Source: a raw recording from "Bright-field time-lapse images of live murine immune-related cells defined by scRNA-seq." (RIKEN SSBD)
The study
The depositors filmed single live mouse cells in bright field, then isolated each with an automated cell picker and profiled it by single-cell RNA sequencing, which gave its type. One set covers three cell lines (T cell, leukemia, hematopoietic progenitor), imaged as a mixture (inferred from the file name); another covers primary blood mononuclear cells.

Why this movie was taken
It is one of many single-cell recordings pairing label-free images with a sequencing-defined type; it was not chosen for a particular event. This cell was assigned to the hematopoietic progenitor line. No treatment, stimulus or control is recorded; medium, temperature and substrate are unknown. Greyscale transmitted light, 20x objective, one focal plane: brightness is optical contrast and depends on focus, not a reporter. 30 frames, 1 min apart, 0 to 29 min. The field is a 32 x 32 µm crop, enlarged 4x from 100 x 100 px (0.08 µm per pixel as shown), with fixed contrast and no averaging. The crop appears to be re-centred on the cell in each frame (inferred), so travel across the dish cannot be read. Any other cell in view would be of unknown type.

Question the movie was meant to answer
What do the shape, outline and internal texture of this cell look like over 29 min, and do they change?

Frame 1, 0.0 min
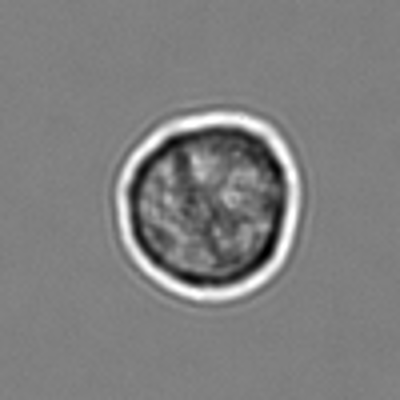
This hematopoietic progenitor is a suspension-type blood cell, and at the start it is rounded, intact and apparently unpolarised. In cells like this, an actin-myosin cortex under the membrane pulls the surface toward a sphere unless adhesion or local actin assembly pushes it out. The outline here is nearly circular, about 13 µm across, with slightly flattened facets and no bleb, lamellipodium or trailing uropod. The facets could reflect uneven cortical tension or shallow ruffles.

Progenitor lines generally carry a large nucleus in a thin shell of cytoplasm packed with ribosomes, mitochondria and vesicles. The interior is coarsely mottled, with lighter patches separated by darker bands. These may be nuclear lobes or folds, chromatin and nucleoli, or organelles lying over the nucleus; without a label, and at one focal plane, I cannot assign them. The continuous sharp edge and textured contents suggest an intact membrane and argue against lysis, though they do not prove viability. No condensed chromosome plate or cleavage furrow is evident, so nothing points clearly to mitosis.

No stimulus is recorded, so the movie probes baseline behaviour: whether the cortex stays quiet or deforms, and whether the contents rearrange, over 29 min. The sequencing supplies the identity; this frame's appearance alone would not.

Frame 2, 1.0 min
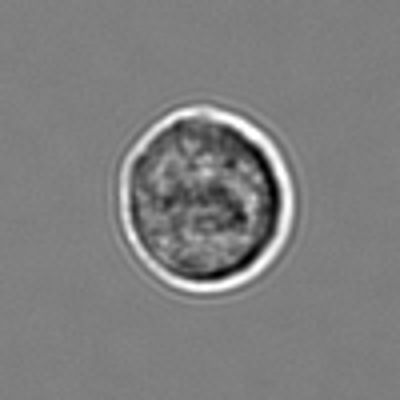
The progenitor stays rounded and intact, but its contents present a quite different pattern after one minute. The dark bands that separated the lighter patches at the start are gone, replaced by a dark, irregular band across the middle and scattered bright and dark spots, and I cannot match individual structures between the two frames. A loosely attached cell could have rolled, bringing another face into view; alternatively, organelles moved by motors and cytoplasmic agitation, or a nucleus turning inside, could reshuffle the view. A small focus shift could contribute too, so this is not evidence of chromatin reorganisation.

The surface has also changed modestly: the flattened facets have shifted, and the outline is slightly narrower, with a blunt corner on one side where the dark inner border is faint. Local cortical relaxation or a shallow actin-driven bulge could do this, but so could rolling of an already uneven cell. No distinct bleb or stable front–rear axis has formed.

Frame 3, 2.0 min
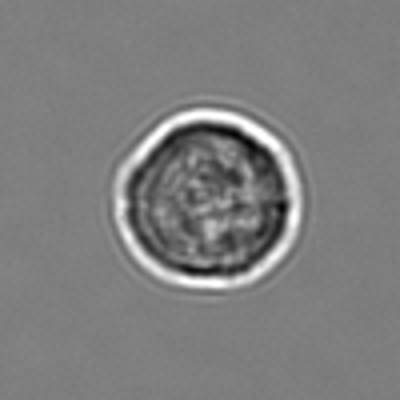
The progenitor keeps changing its surface while remaining round overall. Over this minute it becomes roughly 1 µm wider and slightly shorter. The blunt corner seen at 1 min has smoothed into the contour and regained its dark inner border, while a straighter facet ending in a new shoulder is now clear on a neighbouring flank. A bulge lasting only about a minute fits a cortex whose actin and myosin tension shifts locally and then evens out, and is less like a front committing to migration. An uneven cell rolling could give the same sequence.

The contents have been replaced again: the dark midline band is gone, and small patches are scattered through the centre. That a second minute also leaves nothing traceable makes the band unlikely to be a lasting nuclear feature in a fixed view, and keeps rolling or internal stirring likely. The arcs parallel to the edge may be optical fringes, so I would not read them as a nuclear envelope.

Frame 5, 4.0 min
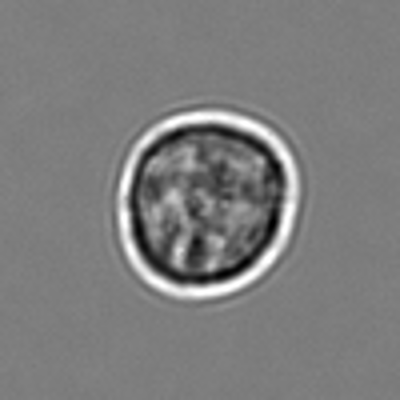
The progenitor makes another brief local deformation, then returns to its smoothest outline so far. At 3 min a low, blunt bulge with a small notch beside it sits on the flank roughly opposite the 2 min shoulder. By 4 min bulge, notch and shoulder are gone, leaving a slightly tilted oval with an even dark inner border. The cell is about 0.5 µm narrower and 0.5 µm taller than at 2 min, so this looks like redistribution rather than swelling.

The bulge was visible in one frame only. In other cells, small blebs also retract within a minute or two as actin and myosin rebuild the cortex beneath them. Something similar is probable here, but a ruffle, or a fixed bump rolled out of view, would look the same. Bumps at different sites without a lasting front still argue against migration.

Inside, a dark wedge between two bright streaks now lies near one edge. It could be a nuclear cleft, organelles or a surface fold; only persistence would show whether it is a stable structure.

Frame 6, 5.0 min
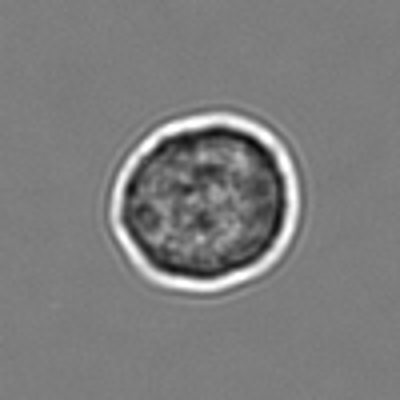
The progenitor's surface has become uneven again a minute after its smoothest state, so that smooth outline was a pause rather than a settled resting shape. The cell is about 0.7 µm wider and a similar amount shorter, with straighter facets meeting at a blunt corner on one flank and shallow dips elsewhere. Opposite changes in the two axes fit reshaping or turning of the cell better than swelling. The dark inner border is faint at the corner, as at 1 min; probably the cortex bulges slightly there or the edge slopes differently, but no bleb or sustained front is evident.

The dark wedge and its flanking bright streaks are gone, replaced by finer, lower-contrast mottling. The wedge therefore fails the persistence test for a stable nuclear cleft in a fixed view. Rolling could explain both the new outline and new contents, though internal stirring or a focus shift remains possible. A small dark ring, roughly 2 µm across, now lies near the corner; it could be a vesicle, but one frame cannot distinguish that from overlapping organelles.

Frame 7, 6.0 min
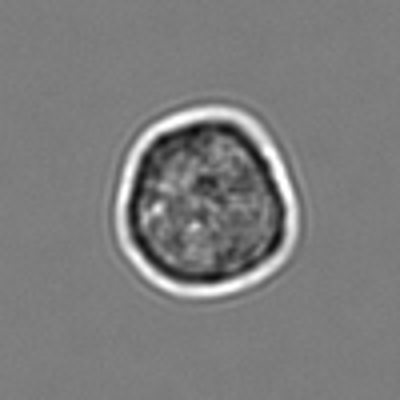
The progenitor makes its most angular outline so far: it is about 0.6 µm narrower and 0.9 µm taller than a minute ago, tapered at one end and broader at the other. One flank has straightened into a long facet with a slight kink partway along, ending at a blunt shoulder. The corner on the opposite flank has rounded off and regained its dark inner border. Uneven cortical tension, with actin-myosin pulling one flank flat while another relaxes, probably explains this, although an irregular cell turning could look similar. The taper is not yet polarity, since there is no lamellipodium or uropod.

The ring near the old corner is gone, with bright spots nearby, so it gains no support as a lasting vesicle. A dark central patch and a bright spot below it resemble structures seen at 5 min, but the contents as a whole do not match between the two minutes, even allowing for a modest turn. The resemblance may be chance, so it cannot rule out a roll; internal rearrangement or a small focus shift also remain possible.

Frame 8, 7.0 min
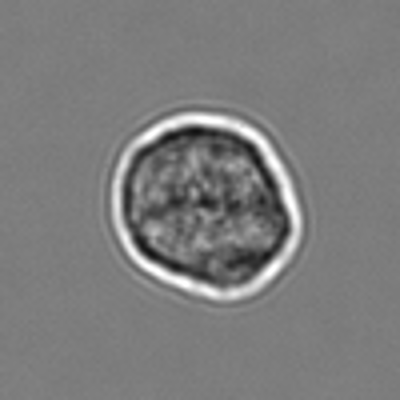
The progenitor shifts its deformation to a new site, pushing out a low, blunt bulge at what was its evenly rounded broad end. The flank beside the bulge has flattened into a long facet, while the older facet on the opposite flank persists without its kink and ends in a sharper shoulder. The cell is about 0.8 µm wider and slightly shorter, so the taper of a minute ago has not developed into polarity. The dark inner border fades at the bulge, probably where a weaker cortex yields to internal pressure. A dark streak lies just inside, but a similar patch was already there at 6 min, so I would not call it cortex left behind by a bleb.

Both bright spots inside are gone, and a broken dark band again crosses the middle, as at 1 min. The central patch may have joined it. A structure turning in and out of view could explain the recurrence, as could chance organelle overlap or focus.

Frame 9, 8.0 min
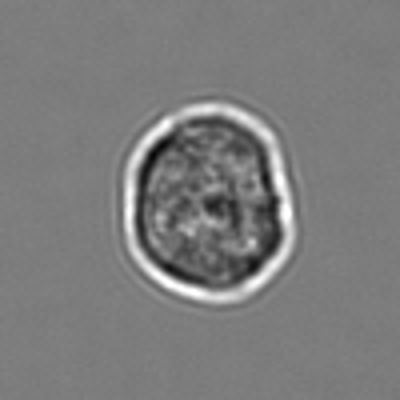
The progenitor swings its long axis by about 45° within a minute and becomes only slightly more elongated. Its longest and shortest dimensions stay near 14 by 12 µm; it is about 1.6 µm narrower and 1 µm taller only along the directions used before. An oval cell turning in the plane would do this without displacing much of its contents. The old bulge has blended into a rounded end and its flattened neighbour has bowed out, so that bulge lasted about a minute. At the opposite end a broad, low cap has formed, with a step at one margin where the dark inner border stops abruptly. A weakly supported patch of cortex yielding to actin-myosin pressure would fit, but a ruffle or tilt would too. The long facet persists, now notched near its shoulder.

The midline band has broken up, but the contents match weakly with those of a minute ago if they turned by about 10–20° in the same direction as the outline. If that match is right, a large roll is unlikely, and the cell partly turned while its surface also reshaped.

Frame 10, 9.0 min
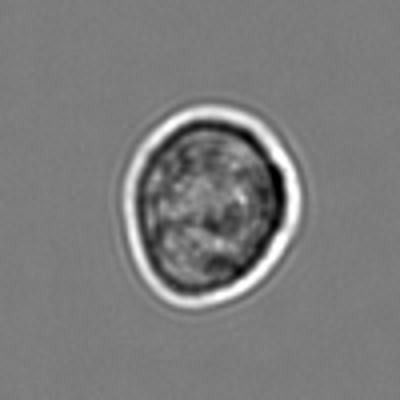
The progenitor pulls in its end cap and bows outward along the flank that had stayed straight since 6 min, so this facet was not a lasting side of the cell. The cap's abrupt step is gone after one minute and the dark inner border is continuous there again. The cell widens by about 0.5 µm with little change in length, and its long axis tilts back by about 20°. A broad bulge with a kink at each margin now replaces the notch and shoulder, while the neighbouring flank flattens toward a narrower, displaced end.

Shifting actin-myosin tension would explain this, with one patch yielding as others tighten. Unlike earlier bulges, this one has a thickened dark border, so its edge probably slopes differently; that does not show cortical actin.

Inside, a central dark patch and a peripheral one lie near where dark patches lay a minute ago, but the contents as a whole no longer match, even allowing for a modest turn. Those two patches therefore cannot tell internal movement from a roll, a tilt or a focus change.

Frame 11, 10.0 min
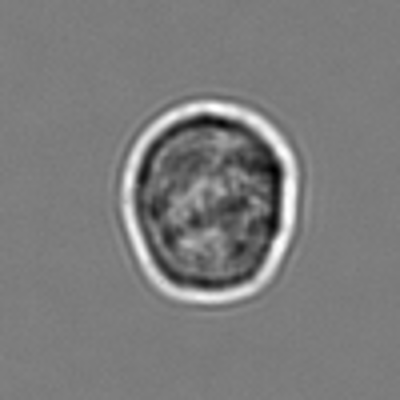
The progenitor flattens the flank bulge that appeared a minute ago without losing its margins. Both kinks remain within about 1 µm of their earlier places, while the surface between them changes from a rounded bow to a straight facet. A local pull-in would explain this best. In blebs of other cells, a rebuilt actin-myosin cortex draws the membrane back between its margins over 1–2 min (PMC4632591). Something similar is possible here, although a ruffle or slight tilt would also fit.

At the narrow end, the tilted taper becomes a broader, flatter base as the neighbouring flank fills out, and the long axis swings by about 12°. Overall length and width barely change, still with no lasting front.

Inside, the pattern can be followed for once: the contents match those of a minute ago if they turned together by about 20°, in the same direction as the long axis. The peripheral patch, now nearer the facet, fits that turn rather than independent movement. The contents turned while the kinks stayed almost in place, so either the interior turned beneath the surface or the kinks re-formed as the whole cell turned. A large roll is unlikely this minute.

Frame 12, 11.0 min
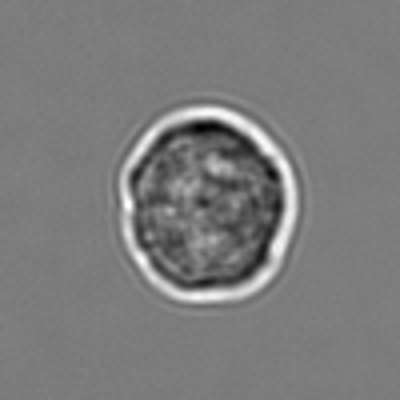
The progenitor now deforms on two opposite flanks at once, after a minute in which most of the change was on one. The flank that was smooth at 10 min pulls into a small notch beside a blunt shoulder, with a straight facet running from the shoulder toward the end. Probably a patch of actin-myosin cortex tightened there while its neighbour yielded, although a shallow ruffle or a tilt could look similar.

Across the cell, the flattened facet bows out again and its kinks lie roughly 1 µm farther apart on each side. That weakens my 10 min reading of a bleb being drawn in between fixed margins; a repeatedly yielding, widening patch fits better. Width is unchanged and length falls by about 0.5 µm, with still no lasting front.

The broad central dark patch is gone, leaving a smaller spot about 2 µm away, and a bright patch appears toward one end. With no reliable matches, turning, stirring and focus all remain possible.

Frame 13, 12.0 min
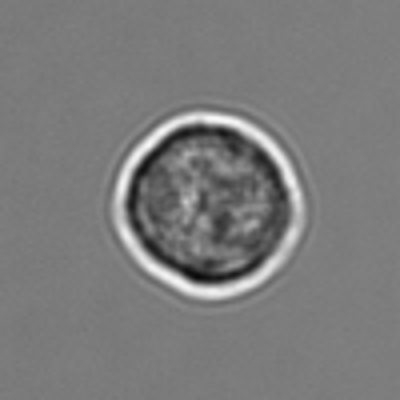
The progenitor rounds up, undoing both flank deformations of the previous minute. The notch and shoulder fill out into a smooth curve with an even dark inner border. Across the cell, the two kinks disappear and the wide bulge becomes one blunt corner, where that border is faint, as at 1 and 5 min. The cell is about 1 µm wider and 0.7 µm shorter, leaving its axes nearly equal; this fits relaxation from an elongated shape, although a tilt could contribute.

Cortical actin-myosin tension has probably evened out around most of the surface, with one patch still yielding. The kinks' loss shows that the flank's margins, traceable for about three minutes, were not permanent features. There is still no lasting front.

Inside, a small dark spot stays near the centre, now drawn into a short streak, with a bright patch beside it that may also persist. If so, a large roll is unlikely. The bright patch toward one end has faded and a new dark patch lies off-centre, perhaps through organelle movement or focus.

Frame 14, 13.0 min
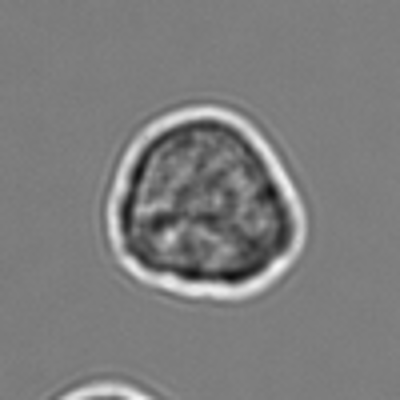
The progenitor loses its brief rounding and becomes a blunt triangle, narrowing to a dome at one end and spreading into a broad base at the other. It widens by about 0.6 µm with little change in length. The blunt corner survives, but has swollen into a rounded lobe and regained a dark inner border. A long facet links it to the dome, while shallow dents break up the base. Probably actin-myosin tightened along the facet and base as the corners yielded, although a tilt could contribute. This is uneven shape, not established polarity.

A neighbour of unknown type now enters the crop beyond the base. Because the progenitor stays centred, the two must have moved at least 1–2 µm relative to each other, but either could have moved or drifted. They remain about 6 µm apart, so direct contact did not cause the reshaping.

The contents again lack convincing matches. A dark bar between bright patches near one edge recalls the 4 min wedge, perhaps a structure returning to view, perhaps chance overlap.

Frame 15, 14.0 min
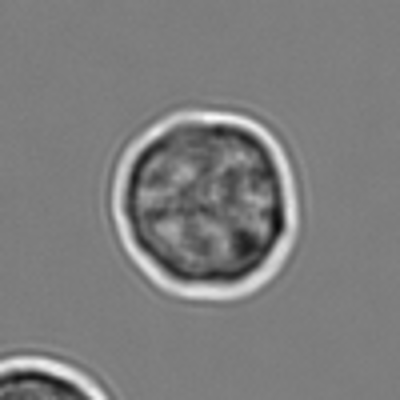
The progenitor pulls in its lobe and recovers a rounder outline within a minute, so the triangular shape led to no lasting axis. A small kink with a thick dark border remains where the lobe was, and the dents along the base become shallower. The cell is about 1 µm narrower and 0.4 µm shorter; its smaller footprint probably means it thickens vertically, though tilt or focus could contribute. Actin-myosin tension has probably drawn the lobe back while the dome yields, flattening to a blunt corner where the dark inner border is faint.

The contents are unusually traceable. The dark bar and the bright patch below it persist in place but fainter, as does a central bright spot, so a large roll is unlikely and real deformation is favoured. A dark patch about 2 µm across strengthens near the former lobe, perhaps organelles packed there or entering focus.

The neighbour shifts about 6 µm sideways relative to the progenitor and stays separate. Crawling by either cell or uneven drift could do this.

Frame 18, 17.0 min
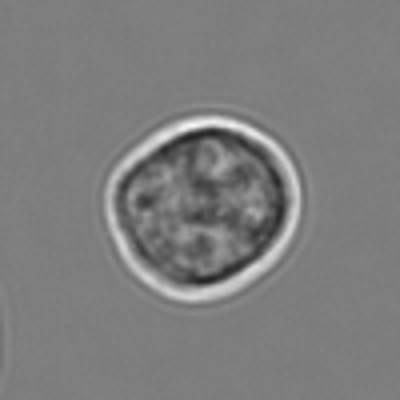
The progenitor goes through another cycle of reshaping, but this time two sides of its outline last longer and its contents stay traceable. The kink left by the old lobe smooths away by 15 min. At 16 min the cell is polygonal, and by 17 min a smoother oval, about 0.8 µm wider and 0.3 µm shorter than at 14 min. The flank beside the former dome stays straight throughout and ends in a blunt corner from 15 min; the opposite flank rounds out at 15 min, then flattens again. Probably actin-myosin tension holds one flank while other patches yield and recover. There is still no leading front.

Inside, the pattern turns as a unit by about 12° from 14 to 15 min, with the outline turning the same way, then by about 18° back by 16 min; to 17 min the match is weaker. The cell therefore rocks in the plane rather than rolling over, at least until 16 min, and nucleus and organelles keep roughly the same arrangement. The dark bar appears to shorten into a spot near the blunt corner. The dark patch beside the old lobe fades, so it was not a lasting accumulation in this view.

The neighbour almost leaves the crop without touching the progenitor, so contact did not drive this reshaping either.

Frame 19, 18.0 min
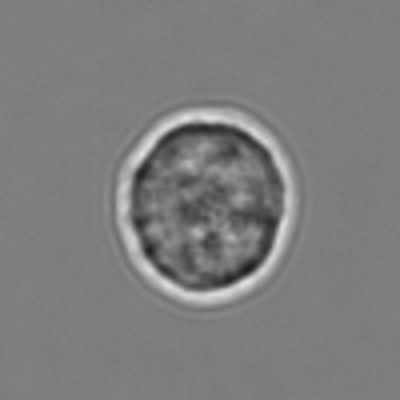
The progenitor's long axis swings by about 60° within a minute, so the cell is about 1.3 µm narrower and 1.1 µm longer along the directions used before. Its longest and shortest dimensions change little, from about 13.7 by 12.1 to 13.5 by 12.1 µm, so this is neither swelling nor a reversed elongation. The contents match those at 17 min if they turned by about 20° the same way, so part of the change is probably the cell turning in the plane. The rest needs reshaping or tilt. The blunt corner present since 15 min is now only a shallow angle, its straight flank shortens, and the flattened opposite flank rounds out, so neither feature became a stable axis. Opposite the old corner, a low bulge now sits between two slight kinks, with a faint dark inner border; probably a new patch of cortex is yielding there as actin-myosin tightens elsewhere.

Inside, the dark spot near the corner and the bright crescent are gone, while the lower central dark patch may persist. A dark streak now reaches inward from one margin of the bulge, perhaps organelles or a surface fold. The halo is broader on some sides, so focus may contribute. The neighbour has left the crop, yet reshaping continues.

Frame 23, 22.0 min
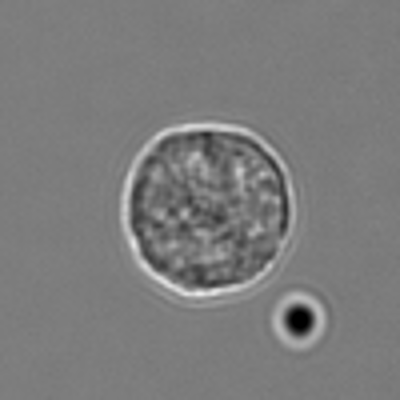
The progenitor goes through another run of short-lived shapes and ends nearly circular, about 0.4 µm wider and 0.7 µm shorter than at 18 min. The bulge present then is gone by 19 min, when two straight facets taper the cell to a blunt base. By 20 min it is a smooth oblique oval; at 21 min one flank dips beside a rounded shoulder, then both even out. Local actin-myosin tightening and yielding probably contributes, and again no lasting front forms. However, the broader part of the halo switches from one end toward the opposite side between 19 and 20 min, so rocking or tilt may explain more of the shape change than I have allowed.

The streak beside the 18 min bulge and an arched pattern at 19 min each fail to persist. The finer mottling and thinner halo at 22 min suggest a focus change rather than reorganised contents.

A small, dense body appears nearby at 22 min, with no bud or neck seen beforehand, so nothing shows the progenitor shed it.

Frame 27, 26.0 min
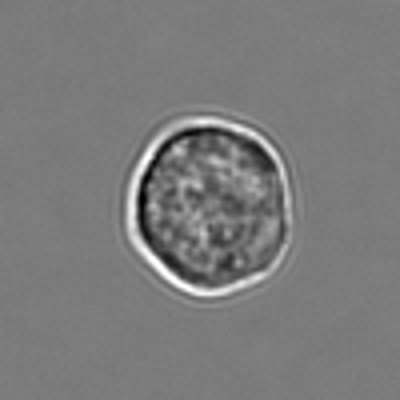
The progenitor keeps cycling through short-lived shapes, now after a probable brief encounter with the dense body. At 23 min a similarly dense object indents or overlaps its edge, on a different flank from the body's 22 min position; by 24 min it is gone, with a faint halo at the crop margin. A drifting particle or cell fragment probably touched or passed over it, although a transient bud is possible.

At 24 min that flank is a straight facet between two corners. Contact might have prompted this, but similar facets formed without it. The opposite flank then has a thin double edge, possibly a shallow bleb, gone by 25 min as the facet bows out. From 25 to 26 min the long axis swings by about 60° while the cell's own length and width each fall by only about 0.5 µm, so an oval turning could explain much of the apparent narrowing. Cortical actin-myosin may also shift tension, and the lopsided halo at 26 min keeps tilt likely.

Streaks at 24 min and marginal dark patches at 25 min largely give way to fine mottling, showing no stable internal structure. No lasting front forms.

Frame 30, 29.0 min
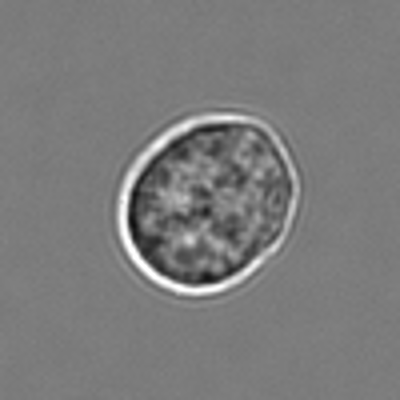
The progenitor keeps moving its weak or raised edge from place to place, and ends the recording intact, as an oblique oval. At 27 min one flank comes to a corner where both the halo and dark border nearly vanish for a few micrometres, opposite a straight facet. By 28 min that edge is sharp again, arguing against rupture, and a pale cap lies at one end. At 29 min the cap is gone and a low, thin-edged bulge between slight kinks occupies the flank that had faded. Probably cortex yields locally and actin-myosin restores it, but a sloping edge turning past focus could look the same.

A pale ring about 2 µm across near the centre at 28 min is gone a minute later, so no lasting vesicle or nucleolus is shown. A neighbour enters the crop then leaves, without contact.

Across 29 min, the progenitor shows continual, reversible reshaping with no division, lysis or lasting front. Its cause, cortical activity or rolling, remains unresolved.

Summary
The hematopoietic progenitor behaves as a rounded suspension cell whose surface keeps deforming and recovering. In such cells a contractile actin-myosin cortex resists internal pressure, and gradients in its tension change cell shape (PMC6080608), so one patch can flatten while another bulges. Starting nearly circular and about 13 µm across, this cell tapers by 6 min, bulges at one end at 7 min, swings its long axis by about 45° by 8 min, and bows one flank outward at 9–11 min. It rounds up at 12 min, becomes bluntly triangular at 13 min, then recovers at 14 min. Most features last one to three minutes; one straight flank lasts from about 14 to 17 min. Several apparent swaps of width and length, at 8, 18 and 26 min, are mainly an oval changing orientation, so the cell both turns and reshapes. A neighbour passes without contact, and a dense body probably touches or overlaps the edge at 23 min. At 29 min the cell is an intact oblique oval with a low, thin-edged bulge. Cortical activity is probable, but rolling was not excluded.

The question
The movie answers this partly. It shows clearly that the progenitor is round to oval or bluntly polygonal, with a mostly sharp edge, and that its outline changes reversibly: near-circular at 0 min, tapered at 6 min, flat-flanked at 10 min, a smoother oval at 17 min and lopsided at 29 min. It shows no division, lysis or lasting migratory front. The interior stays mottled, and in most minutes its pattern cannot be followed to the next frame. The exceptions are 9–10, 13–16 and 17–18 min, when the contents hold together and turn by 0–20° per minute. Another progenitor recording keeps a traceable interior more often, so the rapid loss here need not be typical; turning, tilt, focus and true rearrangement remain possible causes. From about 22 min the bright halo is roughly 40% smaller than before and stays so, which points to a focus or height change rather than shrinkage. One cell cannot show which features mark progenitors; a T cell recording from the same set shows a similar size and a similarly changing rounded outline.

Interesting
1. The progenitor's bulges arise at changing sites and usually recover within minutes. This could reflect a weakly attached, contractile cortex without stable polarity. From 13 to 14 min the lobe is drawn in while the contents stay in place, so that change at least is probably real deformation. The reversibility is certain, the mechanism only moderately likely. Imaging labelled actin and myosin in 3D, with and without a myosin inhibitor, would separate cortical contraction from rolling.

2. The flank's kinks held nearly still at 9–10 min while the surface between them flattened and the contents turned by about 20°; they moved apart at 11 min and vanished at 12 min. The cortex there may detach, reattach and yield over a wider patch, as in blebbing, or the interior may turn beneath the surface. My confidence is low, since tilt or a ruffle could look similar. Membrane, actin and nuclear labels imaged every few seconds would test this.

3. The late edge repeatedly thins: it nearly fades at 27 min, sharpens at 28 min and forms a thin-edged bulge at 29 min. This could be a shallow bleb or a lifted, sloping margin, and the narrower halo since 22 min makes an optical contribution likely. My confidence is low; z-stacks would decide, and a viability dye would check for early damage.

